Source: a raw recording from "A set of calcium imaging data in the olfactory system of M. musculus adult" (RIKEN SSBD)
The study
Two-photon GCaMP imaging in living adult mice of sensory neuron cell bodies, their axon terminals in olfactory bulb glomeruli, and mitral/tufted cells, comparing activity during nasal airflow and during odors at several dilutions.

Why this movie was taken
It is one trial of a concentration series with benzaldehyde and valeraldehyde mixtures and blanks. The mouse is tracheotomized, with artificial sniffing at one cycle per 0.6 s (inferred). GCaMP3 (brighter when calcium rises) is in mitral/tufted cells, probably dendrites in glomeruli (inferred). Odor: a mixture containing valeraldehyde, 1:2700 (from the file label; proportions unknown). Stimulus times were not recorded; onset at about 55 s is inferred from other trials, offset unknown. Both panels show the same 509 x 24 µm strip. Top: gray fluorescence, lightly smoothed. Bottom: dF/F against the mean of 48-53 s, blurred 4 µm: black no change, red +30%, yellow +80%, white +150% or more, blue -25%, cyan -50%. 207 frames, 0.106 s apart, each the mean of 3 scans, cover 48.0-69.8 s of a 73 s recording. Motion and bleaching are uncorrected; no structure is labelled.

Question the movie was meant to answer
Does fluorescence along the strip change during the trial and, if so, where, when and in which direction?

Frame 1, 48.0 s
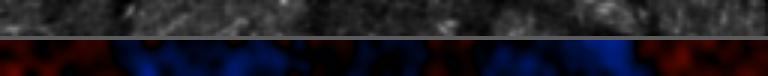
Mitral and tufted cells, the output neurons of the olfactory bulb, are being filmed, probably through their dendritic tufts in glomeruli. Sensory neurons expressing the same odorant receptor generally converge on one or a few glomeruli, where they release glutamate onto these tufts; calcium then enters, and GCaMP3 brightens. Periglomerular and other local interneurons inhibit both the sensory terminals and the tufts, so an odor can lower a glomerulus's output as well as raise it. Airflow itself can also drive the cells, because many sensory neurons are mechanosensitive, and here artificial sniffing probably delivers it every 0.6 s. The trial asks how a dilute valeraldehyde-containing mixture changes that airflow-driven activity.

Now, about 7 s before the inferred odor onset, the cells are in their ongoing, pre-odor state. Textured bright neuropil patches, some about 100 µm across, are separated by darker gaps, as expected of neighbouring glomeruli, though none is identified. Two broad patches sit modestly below their 48-53 s mean, including the one in the close-up, while both ends of the strip are slightly above it. These groups may be at different phases of a sniff-locked rhythm, but one frame cannot separate that from spontaneous fluctuation, noise or tissue movement; the dips are not evidence of odor inhibition.

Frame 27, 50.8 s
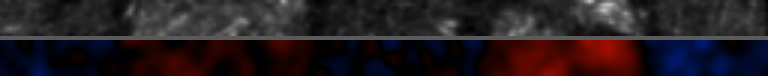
The mitral and tufted cells are fluctuating rhythmically before the odor, in step with the inferred 0.6 s sniff. The tufts in the two neighbouring bright patches toward one end rise and fall together, peaking at 48.3, 48.9, 49.5, 50.1 and 50.8 s. Each peak is about 10% above baseline and each trough about 10% below, as expected if every artificial sniff drives them. The large textured patch swings about half as much and runs slightly ahead. Both ends swing roughly the opposite way by only 2-4%, and the dim stretch between hardly changes.

Probably airflow excites sensory input to some glomeruli early in each cycle, while weaker input or periglomerular inhibition delays others. In other work, mitral and tufted cells lock to different parts of the sniff, mitral cells apparently being held back by stronger inhibition (PMC7378796). The structures hold their lateral positions to about 0.1 µm, but movement in depth at the sniff rate could also contribute to the opposing swings. No sustained change has begun.

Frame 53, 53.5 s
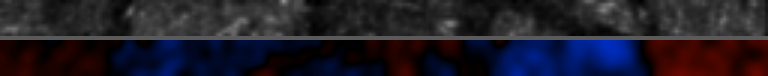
The mitral and tufted cells keep their pre-odor rhythm, which neither grows nor fades. The bright pair peaks at 51.3, 51.9, 52.6 and 53.1 s and bottoms at 51.1, 51.7, 52.2, 52.9 and 53.5 s, swinging between about +9% and -10%. The dip at 53.5 s is therefore an ordinary trough of the sniff rather than odor inhibition.

The groups are not simply in or out of step. The large patch turns slightly before the pair: at 52.1 s it is already near its low of about -5%, while the pair has only begun to fall. The ends peak close to the pair's troughs. Such staggering probably reflects differing sensory drive and inhibition among glomeruli. GCaMP3 releases calcium at about 5 per second at body temperature (PMC4630588), so tufts could produce a 20-point swing within one sniff; sniff-linked movement in depth is still not excluded. The dim stretch stays at baseline, while a small bright structure within it rises with the brighter patches, to about 6-9%.

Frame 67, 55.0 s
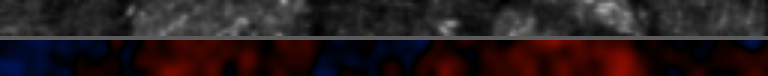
The mitral and tufted cells are still following the sniff-locked rhythm, with no odor response yet distinguishable at the inferred onset. The bright pair peaks at 53.7, 54.3 and 54.9-55.0 s, each near 8-9% above baseline, with troughs of about -10% at 54.0 and 54.7 s. The last peak falls at the usual phase and is no larger than earlier ones.

The large patch keeps its small lead over the pair, roughly 0.05 s: it is already rising through baseline at 54.8 s while the pair is just leaving its trough. An earlier sensory drive to its glomerulus could explain this.

The end beyond the pair creeps upward, its peaks reaching 8-12% where they were 1-7% before. It keeps its rhythm, so slow drift in depth or a change in airflow drive is as likely as any early odor effect. An odor effect would have to outlast a cycle or exceed these ranges.

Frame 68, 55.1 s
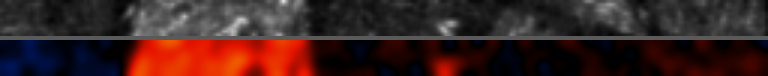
The mitral and tufted tufts in the large patch have probably begun responding to the odor. Within one frame their calcium signal climbs from about 5% to roughly 33% above baseline, across a patch about 120 µm wide with sharp borders. That suggests one glomerulus, or two adjoining ones, whose tufts share a sudden surge of glutamate from sensory terminals tuned to the mixture.

Sniff rhythm alone explains this poorly: at the matching phase, 52.1 s, this patch was slightly below baseline and its swings never passed about 9%. Movement in depth is also less likely, since the texture stays in place and the bright pair falls back to baseline, as it usually does at this phase.

The small bright structure in the dim stretch also rises, to about 16%, now without the pair; it may be a dendrite or cell receiving the same input. The end beside the large patch was already slightly low, so no new inhibition is evident. The rise exceeds the earlier range but has not yet outlasted a sniff.

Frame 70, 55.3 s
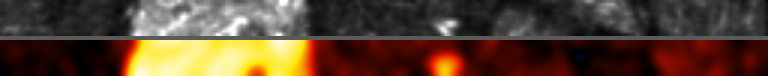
The mitral and tufted tufts in the large patch are now strongly activated, almost certainly by the odor. Their calcium signal climbs from about 33% to 78%, then to roughly 107% above baseline, within 0.2 s, far beyond any earlier sniff swing. The rise fills the same sharply bounded territory without spreading, as expected if sensory terminals release glutamate onto its tufts together; coupling among sister cells may help. One small spot inside stays dimmer, possibly a weakly responding cell or a vessel.

The small structure in the dim stretch climbs in parallel, to about 50%, which supports shared excitation, though its link to the large patch is unproven. The bright pair dips only to -3% and is about 5% above baseline by 55.3 s, a phase at which it normally sits near its -10% trough. Its tufts may therefore be starting to be excited too, a little later than the large patch. The dim stretch also reaches about 9%, beyond its earlier range, while both ends remain near their sniff range; no surrounding inhibition is visible. Whether the activation outlasts a sniff is still open.

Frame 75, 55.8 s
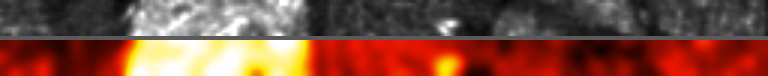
The mitral and tufted tufts in the large patch are holding their odor response and adding to it with the next sniff. Their calcium eases from about 110% to 90% above baseline by 55.6 s, then climbs to roughly 128% by 55.8 s. A fresh glutamate pulse probably arrives before calcium and GCaMP3 have recovered. The small bright structure repeats the pattern, dipping from 51% to 38% and reaching 64%, strengthening the case for shared input.

The odor also excites other glomeruli, more weakly and slightly later. Tufts in the bright pair jump to about 36% and 29% at 55.5 s, and at 55.8 s remain about 15% above baseline where their rhythm predicts -10%. Their sniff rhythm rides on this lift of some 20-25 points, so it is more than a larger airflow peak. The dim stretch climbs to about 25% and keeps rising as the large patch dips, so stray light from the patch alone explains it poorly.

Both ends join last, the one beyond the pair reaching about 22% and the one beside the large patch 14%, above their earlier range.

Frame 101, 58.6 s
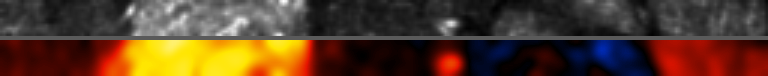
The mitral and tufted tufts in the large patch sustain their odor response for about six sniffs, settling the open question, while the bright pair reverses. The large patch rises and falls by about 20% with each sniff as its peaks shrink slowly, from 129% at 55.9 s to 115% at 58.3 s, with troughs of 86% down to 75%. Sensory adaptation or feedback inhibition of the terminals probably trims the input. These peaks come about 0.15 s earlier in the sniff than its airflow peaks did; in other work, mitral cells advance their firing when odor drive overcomes inhibition (PMC7378796).

The pair's excitation is brief. Its peaks fall from 24% at 56.0 s to 10% at 57.3 s and -2% at 58.5 s, and its trough at 58.3 s reaches -12%. Delayed interneuron inhibition or fading sensory drive could explain this.

The dim stretch fades from 26% to about 6% by 56.9 s, a remainder no larger than in a blank trial. Both ends stay excited: the one beyond the pair peaks near 38% at 56.6 s and then swings between about 17% and 36%, while the one beside the large patch reaches about 20%. The small structure continues at 25-55%.

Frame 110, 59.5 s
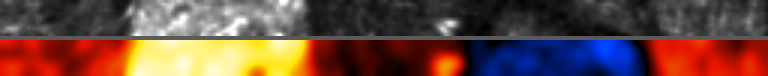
The mitral and tufted cells hold two opposite odor-period states, each still paced by sniffing. Tufts in the large patch swing from about 75% above baseline at 58.6 s to 113% at 58.9 s, fall to 73% at 59.2 s and recover to 111% by 59.5 s; renewed glutamate input probably drives each rise.

The bright pair now stays below baseline through a full cycle. Its troughs at 58.8 and 59.4 s reach about -14 and -16%, clearly below the -10% before odor, and its peak at 59.1 s reaches only -4% instead of +9%. Its mean has dropped and its sniff swing has nearly halved. Interneuron inhibition of airflow-driven activity could do this, but in other work mitral/tufted suppression nearly always accompanies a fall in glutamate input (PMC8059884), so weaker sensory drive is at least as likely.

The large patch, the small structure and both ends now peak near the pair's troughs, although the large patch peaked almost with the pair before odor. A single sniff-linked movement would not readily reverse that relation, so odor and airflow probably drive this patch at different sniff phases.

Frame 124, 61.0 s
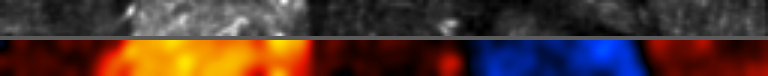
The mitral and tufted tufts in the large patch are slowly losing odor excitation while still following each sniff. Successive calcium peaks shrink from about 111% above baseline at 59.5 s to 105% at 60.2 s and 101% at 60.7 s; the troughs hold near 72% until 61.0 s, when one reaches 60%. Because highs and then lows fall, this is a real decline. Glutamate input is probably waning, through odor ending, sensory adaptation or presynaptic inhibition; with offset unknown, the frames cannot choose.

The small bright structure declines alongside it, its peaks falling from 45% to 36%. The ends largely hold: the one beyond the pair still peaks at 25-28% and the one beside the large patch at 22-24%, so their lows near 11% at 61.0 s are mostly sniff troughs.

The bright pair sinks further. Its peaks reach -6, -10 and -12% at 59.7, 60.3 and 60.8 s, and its troughs about -18%, so suppression is still deepening as the strongest excitation wanes.

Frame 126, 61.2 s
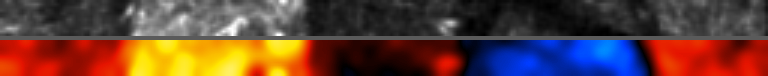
The mitral and tufted tufts in the large patch are answering another sniff, so their odor excitation is waning but not over. Their calcium recovers from about 60% to roughly 73% above baseline in 0.2 s, still inside the same sharp borders, probably on a fresh pulse of glutamate. As the cycle's peak may still be coming, this rise cannot yet show whether the decline continues.

Both ends climb with it, from about 11% to 25-27%, mostly in the last 0.1 s. They thus regain their earlier raised level, so the low at 61.0 s was mainly a sniff trough. The small bright structure rises only slightly, and the dim stretch stays near 6%.

The bright pair sinks to about -17% and -25% in its two patches, at its usual trough phase but roughly twice as deep as before odor and the lowest so far. This strengthens the case that odor lowers its output, through inhibition or reduced sensory drive, rather than merely removing its peaks. Sniff-linked movement in depth may still shape part of the swing.

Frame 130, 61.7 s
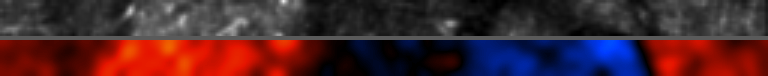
The mitral and tufted tufts in the large patch are now losing their odor excitation quickly, which answers whether the decline continues. Their calcium peaks at only about 73% above baseline at 61.2 s, then falls to roughly 54% at 61.4 s, 39% at 61.5 s and 28% by 61.7 s, well below the previous trough of 60%. A fall to less than half in about 0.4 s is plausible for calcium and GCaMP3 decaying after glutamate drive drops sharply, perhaps because odor delivery is ending, though adaptation or inhibition remains possible.

The small bright structure fades in parallel, from about 23% to 3%, as shared input would predict, while the dim stretch slips just below baseline. The ends fall later and less: the one beyond the pair peaks at 32% at 61.4 s before dropping to 19%, and the one beside the large patch falls from 27% to 14%.

The bright pair recovers only from about -21% to -10% at its expected peak, then slips to -13%. Its suppression is therefore outlasting the strongest excitation, consistent with lingering interneuron inhibition or reduced sensory drive.

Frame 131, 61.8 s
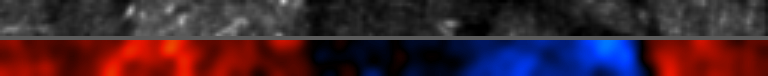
The mitral and tufted tufts in the large patch keep losing calcium and now miss a sniff-locked rise. One cycle earlier, by 61.2 s, they were climbing again; at this phase they instead fall from about 28% to roughly 18% above baseline. The pair still sinks, to about -15 and -21%, at its usual trough phase, so the airflow rhythm probably continues while the odor-driven glutamate pulse fails. That favours the odor ending over a pause in airflow, though strong adaptation or presynaptic inhibition could look similar, and this is one frame.

The decay is uneven: tufts nearer the dim stretch drop to about 14%, while those toward the neighbouring end hold near 25%, with spots near 30-40%. This could reflect cells with different residual calcium, or two adjoining glomeruli, a possibility raised at the response's start.

The small bright structure reaches about baseline, again fading with the patch. The two ends hold steadier, near 15-18%, so their excitation is decaying more slowly.

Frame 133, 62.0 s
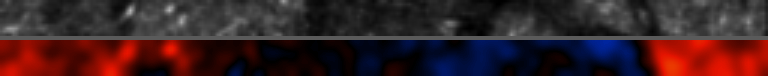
The mitral and tufted tufts in the large patch have now lost most of their odor excitation, and a second sample strengthens the missed sniff. Their calcium falls from about 18% above baseline to 11%, then to 6% on average, so the odor-driven glutamate pulse probably failed rather than arriving late. The decay stays uneven: the half nearer the dim stretch reaches roughly baseline, while small bright structures toward and at the border with the neighbouring end hold near 30%. These may be cells or dendrites with separate input, or part of an adjoining glomerulus. The small structure in the dim stretch is already about 7% below baseline.

The bright pair recovers from about -15 and -21% to -3 and -7% as its usual peak approaches, so its tufts still follow airflow; this is already higher than any peak of the late odor period, which hints that suppression is easing.

The end beyond the pair rises to about 25% as the large patch empties, so its excitation is not simply a weaker copy, though slow drift in depth could still hold it up.

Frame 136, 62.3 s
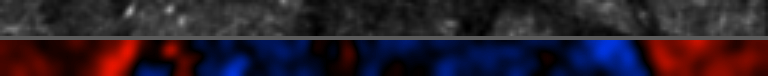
The mitral and tufted tufts in the large patch have finished their odor response: their calcium slips from about 6% above baseline to 2% below it by 62.3 s, the half nearer the dim stretch reaching -6%. This need not be post-odor inhibition, since the same patch dipped about 5% in each sniff before odor; it may simply be returning to its airflow rhythm. Structures at its border stay near 30%, supporting separate or longer-lasting input there, while a spot inside fades to about 20%.

The bright pair briefly reaches about baseline at 62.1 s, one patch slightly above and the other slightly below, then sinks again to about -4% and -13%, on the way to its usual trough. That peak is well above the -12% to -6% peaks of the late odor period but short of the pre-odor +9%, so its suppression is probably easing, not gone.

Both ends decline too, the one beside the large patch to about 9% and the one beyond the pair from 25% to 14%. Sniff rhythm could explain much of this, so lasting decay there is unproven.

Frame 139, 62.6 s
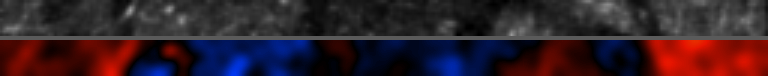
The mitral and tufted tufts in the bright pair are escaping their odor-period suppression. Their calcium falls to about -9% and -17% at 62.4 s, the usual sniff trough but shallower than at 61.8 s, then at 62.6 s climbs within one frame to about +4% in the patch nearer the dim stretch and to baseline in the other. The expected peak is still arriving, yet this already slightly exceeds the one at 62.1 s. Waning interneuron inhibition or recovering airflow drive could explain it. The jump of 8-10 points is normal for this rhythm.

The large patch does not join in. It slides from -2% to -6%, and to -10% in the half nearer the dim stretch, through the phase at which it was rising before odor (54.8 s). This weakens my idea that it was simply resuming its rhythm; mild post-odor inhibition or tired sensory input is possible. The small bright structure is also about 13% low.

The end beyond the pair rises from about 14% to 23%, so its dip at 62.3 s was mostly a sniff trough.

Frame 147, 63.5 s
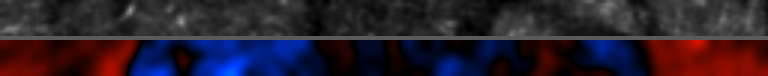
The mitral and tufted cells are settling into a post-odor state in which the airflow rhythm returns to the bright pair while the former responders stay depressed. The pair's patch nearer the dim stretch peaks at 5% at 62.7 s, falls to -9% by 63.0 s and peaks at 8% at 63.2 s, essentially its pre-odor swing. The other patch recovers a similar rhythm around a lower level, from about -15% to +2%. Suppression has thus lifted almost fully in one patch and mostly in the other.

The large patch instead stays below baseline through more than a full sniff, slipping from -6% to -11%, with its rhythm almost abolished; before odor it swung by about 5% each way. That makes a simple airflow trough unlikely. Lingering inhibition or adapted sensory terminals probably hold it down, though bleaching or slow drift in depth could contribute to the lower level. The small bright structure is similarly low and unrhythmic, as shared input predicts.

Both ends still swing roughly opposite the pair, the one beyond it remaining about 14-23% raised and the one beside the large patch 8-17%.

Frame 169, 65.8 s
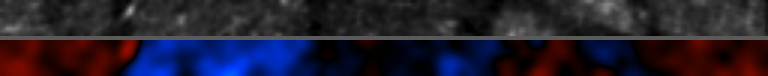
The mitral and tufted tufts hold their divided post-odor state for almost four more sniffs. In the large patch, calcium drifts from about 11% to 15% below baseline and shows almost none of its former rhythm, about 1% instead of 5%; the small bright structure remains about 11% low and equally flat. Airflow still paces the pair, so the large patch has probably lost its response to it, through adapted sensory terminals or lasting inhibition. In other work, reduced mitral/tufted responses after a long odor were traced to the sensory input rather than to depressed synapses in the bulb (PMC4585128). In a blank trial a similar patch kept its rhythm, so bleaching alone cannot explain the loss.

The pair remains rhythmic and close to its pre-odor swing: the patch nearer the dim stretch peaks at 7-8% and dips to about -7%, while the other moves between about +3% and -15%, still somewhat lowered.

The end beyond the pair still peaks at 17-19%, but its troughs fall to about 5% at 64.6 and 65.8 s, against 14% at 62.3 s. Its excitation is probably starting to fade.

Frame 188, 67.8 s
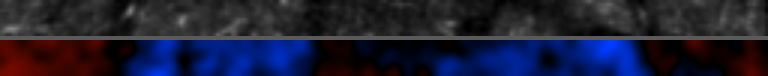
The end beyond the pair is now losing its prolonged odor-period excitation: its calcium peaks at about 13% above baseline at 66.1-66.2 s, 9% at 66.6 s and 4% at 67.3 s, and dips to baseline by 67.6 s. At the phase of the pair's trough, this end was near 18% at 61.8 s but only 2-3% at 67.2 and 67.8 s, so this is more than a sniff swing. Residual transmitter input or slow calcium clearance could explain why it outlasted the large patch by several seconds.

The pair still follows airflow with nearly its pre-odor swing, peaking at 3-6% in one patch and near baseline in the other, and dipping to about -10% and -16%. Its average has slid a few percent, about as much as in a blank trial, so this need not be returning suppression.

The large patch stays 12-16% below baseline with hardly any rhythm, and the small bright structure is also low. Because the dim stretch holds near baseline and the opposite end is still slightly raised, uniform bleaching is unlikely; lasting inhibition, adapted input or local depth drift remain possible.

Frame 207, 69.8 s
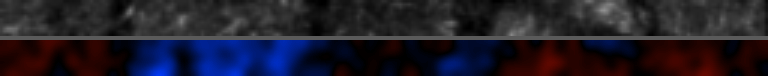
The mitral and tufted cells end the recording with airflow again pacing the pair almost as before odor, while the strongest odor responder remains depressed. The pair's patch nearer the dim stretch peaks at about 1-6% at 68.1, 68.7, 69.3 and 69.8 s and dips to -10%; the other moves between about +1% and -17%. The swing is about 85-90% of its pre-odor size around a slightly lower average, so sniff-driven input persists.

The large patch stays about 12-15% below baseline with hardly any rhythm, more than 7 s after its response ended, and the small bright structure also remains about 11% low. Adapted sensory terminals or lasting inhibition could explain this. In a blank trial a similar patch drifted about 7% down by this time but kept its rhythm, so bleaching or drift could account for part of the lower level but not readily for the lost rhythm.

The end beyond the pair now varies between slightly below baseline and +6%, and the one beside the large patch between about 1% and 8%, so their excitation is nearly gone.

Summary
Receptor-matched sensory terminals excite the mitral and tufted tufts of a glomerulus, while local interneurons can restrain both, so airflow and odor together shape bulb output. Before odor (48.0-55.0 s), tufts in the bright pair swung about 10% either side of baseline at the 0.6 s sniff; the large patch swung by half as much, almost in step. At 55.1 s calcium surged in the large patch, reaching about 107% by 55.3 s and 128% by 55.8 s, within sharp borders that suggest one glomerulus or two adjoining ones. Its sniff peaks, now at a different phase, eased from 129% to 101% by 60.7 s, and the response collapsed between 61.3 and 62.0 s. A small bright structure followed it. The pair was first excited, to about 32% at 55.5 s, then driven below baseline from about 58.5 s, to -21% at 61.2 s, and recovered nearly its full rhythm by about 63.2 s. Both ends rose from about 55.7 s, to roughly 20-38%, and faded over several seconds. The large patch stayed 10-16% below baseline from about 63.4 s to 69.8 s, with its airflow rhythm almost gone. Glutamate drive, adaptation and inhibition are inferred, not seen.

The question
Yes, fluorescence changes, in most of the strip and in both directions. The large patch rises at 55.1 s, is strong at 55.3 s, remains near 73% at 61.2 s, is just below baseline at 62.3 s and about 12% low at 69.8 s. The small bright structure rises with it. The dim stretch rises briefly, to about 26%; its later 6% is no larger than in the blank. The pair rises at 55.3-57 s, then falls: by 61.2 s its trough is twice as deep as before odor. The end beside the large patch rises to 20-27% and the end beyond the pair to 38%. A blank trial of the series shows neither the large rises nor the pair's sequence, and a 1:900 trial of a valeraldehyde mixture repeats both, so odor is the likely cause for all of these. The blank's field matches only approximately and probably differs in depth. Stimulus times are unrecorded and motion is uncorrected, so exact latencies and small shifts of a few percent remain uncertain, and one trial per dilution cannot establish concentration dependence.

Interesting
1. The large patch stays depressed and nearly loses its airflow rhythm for over 7 s after its response. Adapted sensory terminals or lasting inhibition could silence its airflow drive. Fairly sure of the lost rhythm, which persisted in the blank; less sure how much of the drop is real, since the blank patch also drifted down about 7%. Imaging terminals and tufts together with a calcium-independent reference, with and without GABA receptor blockers, would separate these.

2. The pair is excited for about three sniffs and then suppressed, its mean falling and its sniff swing nearly halving. Fairly sure of the sequence. Delayed interneuron inhibition would fit, but in other work mitral/tufted suppression usually accompanies reduced glutamate input (PMC8059884). Imaging glutamate and calcium together, pausing airflow and blocking GABA receptors would test this.

3. In the large patch, odor-driven peaks come about 0.15 s earlier in the sniff than its airflow-driven peaks, turning near-synchrony with the pair into near-opposition. Odor and airflow may drive the glomerulus through inputs of different timing, or strong odor drive may overcome inhibition. Fairly sure of the shift, unsure of the cause; whether it is instead a delay of about 0.45 s cannot be decided from a periodic signal. Recording the sniff pump and varying its rate would show which.

